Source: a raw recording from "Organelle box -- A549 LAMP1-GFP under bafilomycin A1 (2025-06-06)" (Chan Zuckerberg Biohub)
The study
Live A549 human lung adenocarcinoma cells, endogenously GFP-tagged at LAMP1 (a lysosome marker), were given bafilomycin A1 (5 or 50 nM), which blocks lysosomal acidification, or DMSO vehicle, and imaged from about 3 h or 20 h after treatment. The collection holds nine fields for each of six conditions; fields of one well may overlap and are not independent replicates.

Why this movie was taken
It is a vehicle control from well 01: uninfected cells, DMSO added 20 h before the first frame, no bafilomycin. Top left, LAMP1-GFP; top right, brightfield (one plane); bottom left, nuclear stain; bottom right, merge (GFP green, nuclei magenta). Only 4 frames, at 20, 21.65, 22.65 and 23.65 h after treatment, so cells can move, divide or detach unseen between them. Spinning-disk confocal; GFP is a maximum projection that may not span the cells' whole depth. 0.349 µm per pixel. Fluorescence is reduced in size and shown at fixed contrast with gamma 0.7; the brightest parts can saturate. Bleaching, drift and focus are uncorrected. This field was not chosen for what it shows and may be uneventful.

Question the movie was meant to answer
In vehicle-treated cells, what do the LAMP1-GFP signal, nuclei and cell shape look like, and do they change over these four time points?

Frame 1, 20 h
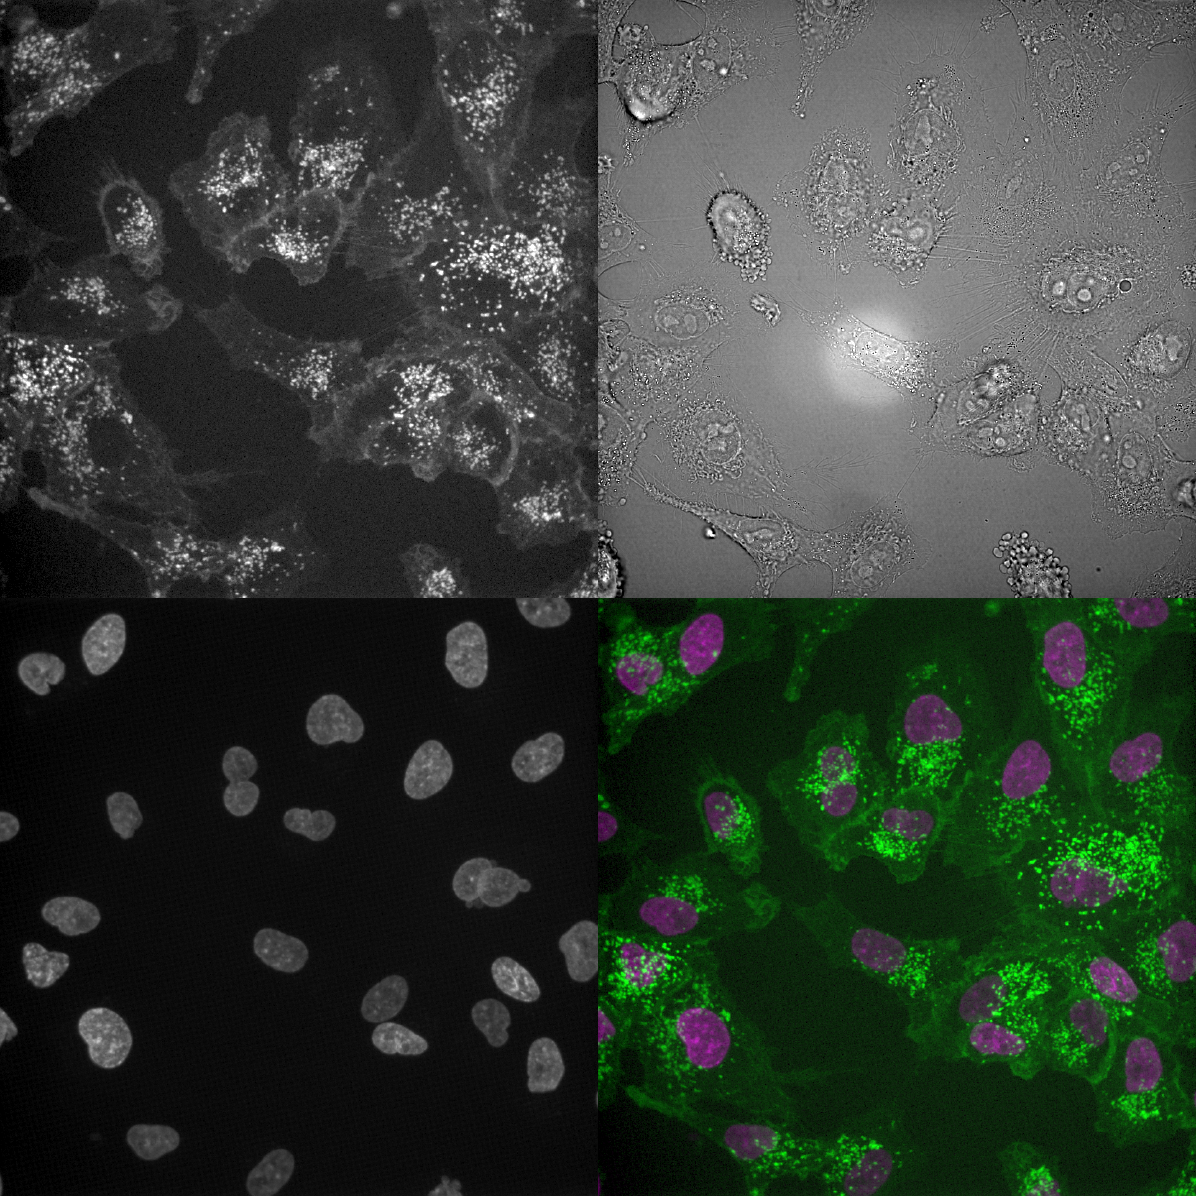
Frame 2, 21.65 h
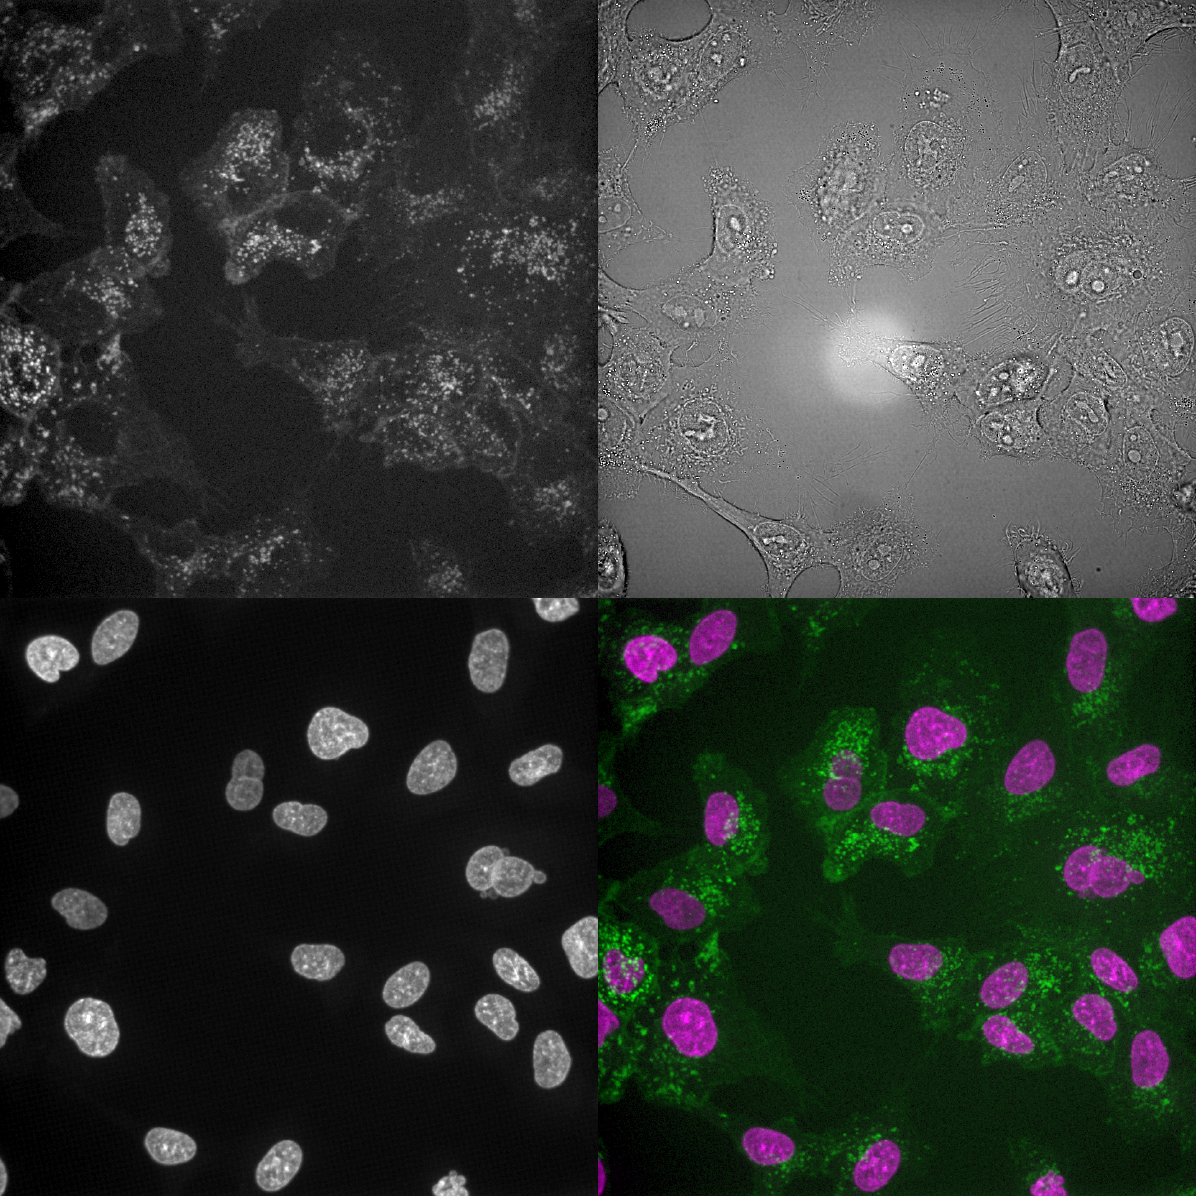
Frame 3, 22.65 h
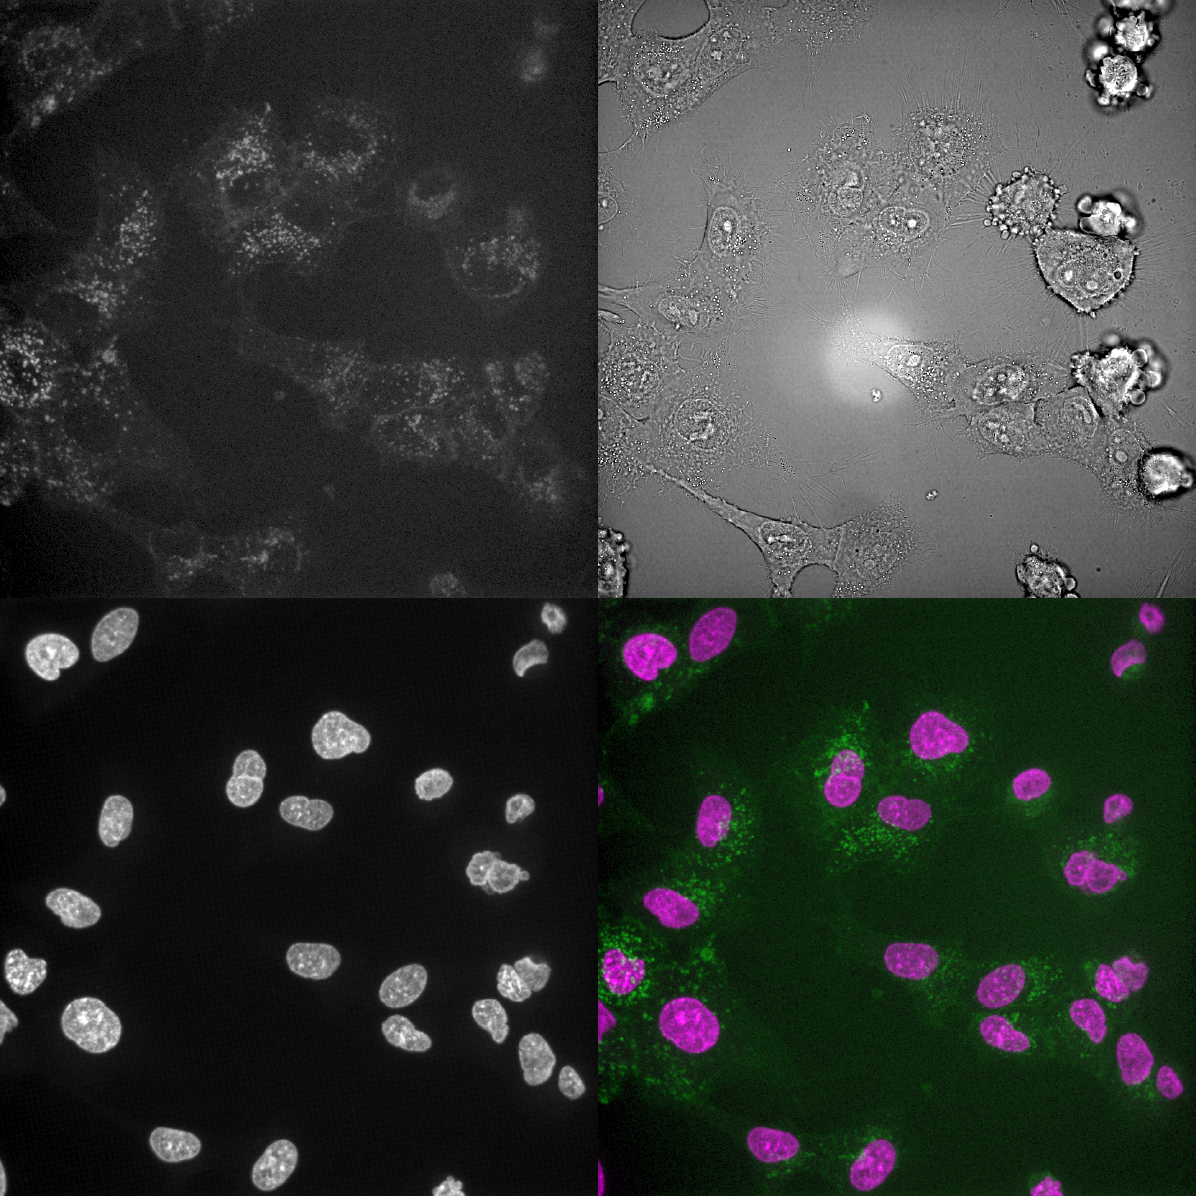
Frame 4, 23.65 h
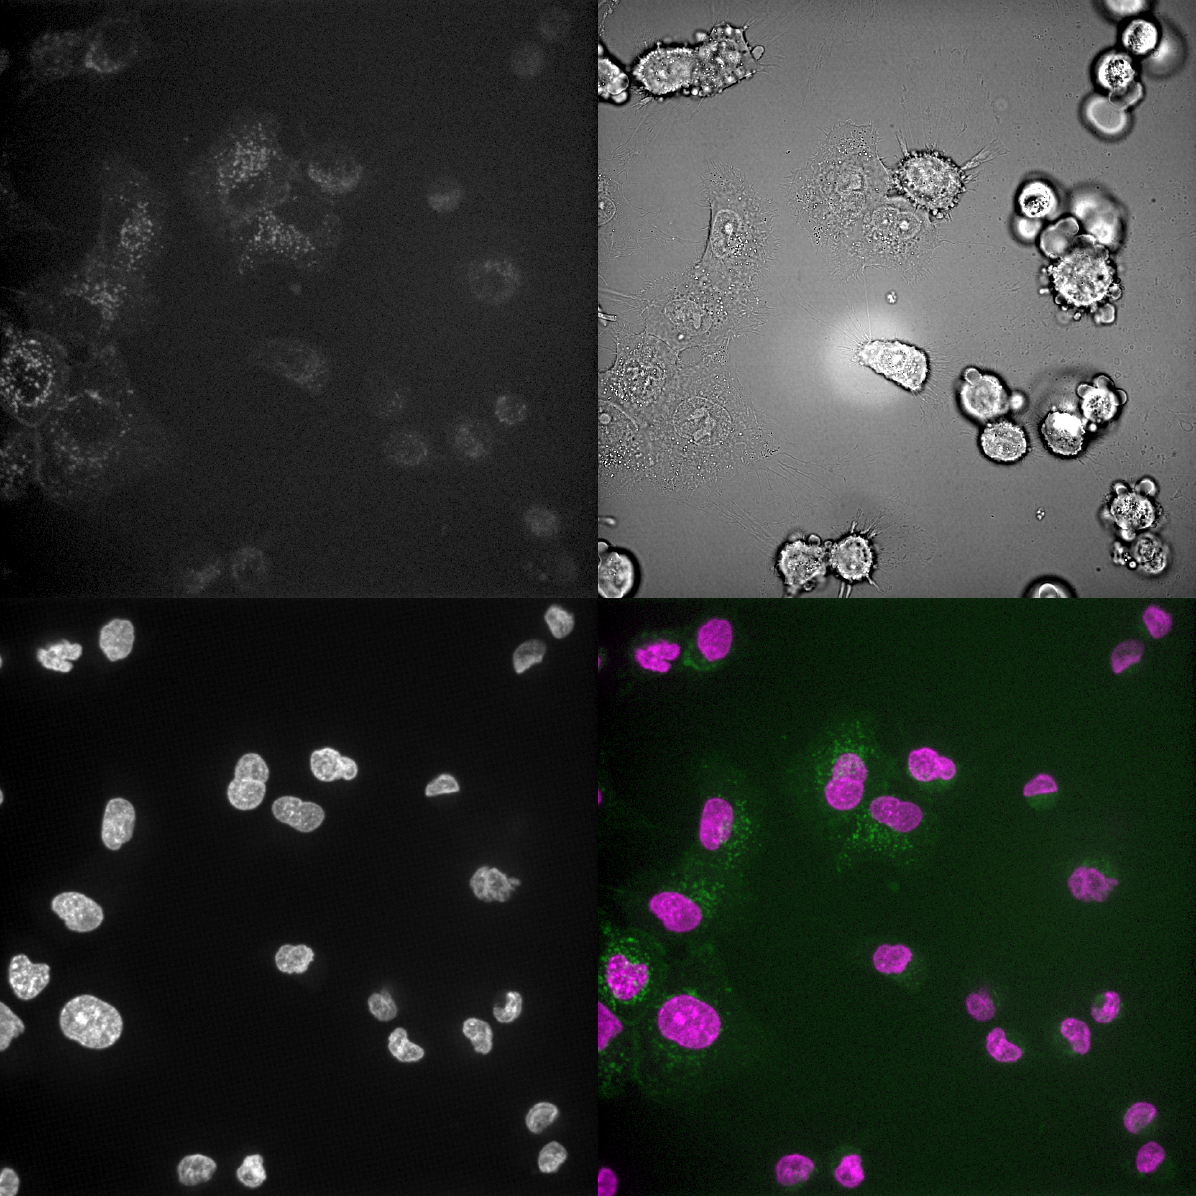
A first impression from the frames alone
Adhesion collapses from the doubly imaged side of the field toward the singly imaged side. Undrugged, spread cells round and bleb first on the right (22.65 h). By 23.65 h the central cell, upper-left pair, lower pair and one cell of the upper trio have followed, while left-hand cells stay flat. Per the notes, all seven tracked nuclei in the shared strip shrank by more than a quarter, against five of eleven elsewhere. The order fits cumulative phototoxicity, but a factor spreading from dying cells, or a gradient in attachment, would give the same order. This matters because the collapse could be mistaken for a drug effect.

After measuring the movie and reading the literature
Undrugged cells round up from one side
In an undrugged control, 8 of 11 cells in the strip also filmed by a neighbouring field had rounded or begun to round an hour before any of the other 14 cells; imaging light is a likely but untested cause, and the neighbouring field shows no such border.

Two tests the light-damage claim needs come first. A region never imaged, with the exposure log, is unavailable. A step in collapse at the overlap border in another field could be tried only in 001001, and it came out against: by brightfield 7 of 11 cells in the shared part and 12 of 17 beyond it had collapsed at 22.65 h; by nuclear area 3 of 7 and 7 of 10. Further, unseen neighbouring fields could hide a step, but that is speculation.

What is seen: in the main field cells lose their hold from the right. At 21.65 h no cell of 25 has rounded. At 22.65 h, 8 of 11 in the strip shared with 001001 have rounded or begun to, and 0 of 14 elsewhere. By 23.65 h six of those fourteen have followed by eye: the central cell, upper-left pair, lower pair and one of the upper trio. Nuclear shrinkage agrees but is weaker: 3 of 7 against 0 of 11, then 6 of 6 against 5 of 11. The strip's double imaging is established by registration at 0.98, and 001001's separate images show the same cells rounded. The GFP projection cannot create rounding in the single-plane brightfield. The collapse is shared with 001001 and 000000, but not with corner 002002 (0 of 16 nuclei shrunken) or the two opened 3 h fields (0 of 10, 0 of 17).

What is inferred: LAMP1-GFP loss before rounding might report light dose. In wide discs the shared strip kept 0.54 against 0.72 elsewhere, and four edge cells that later fell kept less than ten middle cells. But the first difference disappears in small discs, there is no second step an hour later, bleaching does not separate the six fallen from the eight spared cells (p=0.18), and it fails within the other well-01 fields. Changes in spreading, focus and the limited depth of the projection could produce it. Distance to collapsed neighbours does no better (p=0.18).

I rate imaging damage, probably with the DNA dye, the likeliest cause at about 55%, a well or attachment gradient 25%, and a spreading influence 12%. Light damage by dose and wavelength is established (PMC4611486; PMC12738901); bystander death exists with added photosensitisers (PMC6829494). I found no paper on collapse ordered by overlapping fields, and the record reports none. What remains new is one field's ordering. Its use is practical: in the three collapsing fields opened from this well, the last two frames are a poor baseline for drug comparison.

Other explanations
1. Well-level stress or an attachment gradient (temperature, medium, evaporation, 20 h after vehicle), about 25%. For: no border step in 001001; the 3 h fields and corner 002002 stay spread. Against: does not itself predict more GFP loss beforehand, though that loss is not robust. Untested: needs unimaged cells.
2. A factor or pull spreading from collapsing cells, about 12%. For: collapse spreads leftward; no border step; PMC6829494 shows bystander death at ~80-100 µm within 1-2 h of photosensitiser activation. Against: outside the strip, distance to the nearest collapsed cell does not significantly separate fallen from spared cells (36-139 vs 49-165 µm, p=0.18, n=6 and 8); the test is weak. The distant upper-left pair fell while two of the upper trio stayed.
3. DNA-dye loading alone, about 5%. For: frame 2 nuclear signal was higher in main, 001001 and 000000 (122, 137, 141) than in 002002 and DMSO 3 h (89, 78). Against: bafilomycin 3 h reached 122 without collapse; main left and right were similar (120 and 128).
4. Focus, projection or display artefact: under 2% for the rounding; it remains a serious possibility for the bleaching measurements.
5. Mitotic rounding: unlikely (about 1%); nuclei shrink and most cells bleb together.

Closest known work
Nearest: PMC4611486 (passages opened): light damage to live cultured cells rises with dose and shorter wavelength, strongest at 405 nm; cytoskeleton is disrupted sharply at the edge of the lit area. Same: position-dependent damage by light. Differs: known, intense super-resolution doses, not overlapping spinning-disk fields. Left as new: only the order of rounding relative to a field overlap in this one raw field.
PMC12738901 (passages opened): dose- and wavelength-dependent mitotic delay and more dead cells, read in brightfield; CHO and HeLa, controlled exposure.
PMC11468280 (passages opened): Hoechst and its excitation light can be harmful, but a low dose is tolerated for 5 days; its tiles overlapped by 100 µm without a reported collapse in the passages read.
PMC6829494 (passages opened): bystander death around one photosensitised melanoma cell; an added photosensitiser makes it a different system.
PMC8718804 (abstract only): blue light alters PC3 motility.
Nothing found on collapse ordered by overlapping fields.

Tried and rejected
Brightfield registration was weak (<0.5) and not used. Vertical overlap with 002002 or 000000 was sought; nuclear hits up to 0.96 changed position between frames and disagreed across channels. Main/001001 GFP ratio in the shared strip is confounded by dim field edges (1.6 falling to 1.05), so acquisition order could not be inferred. Column means mix cell density with bleaching. Per-cell bleaching was retested with four disc sizes and three background choices: the main-strip difference holds at 45-60 px, mostly not at 35 px, and vanishes at 25 px. An undeclared folder (other9) was loaded in one script but not measured or viewed.

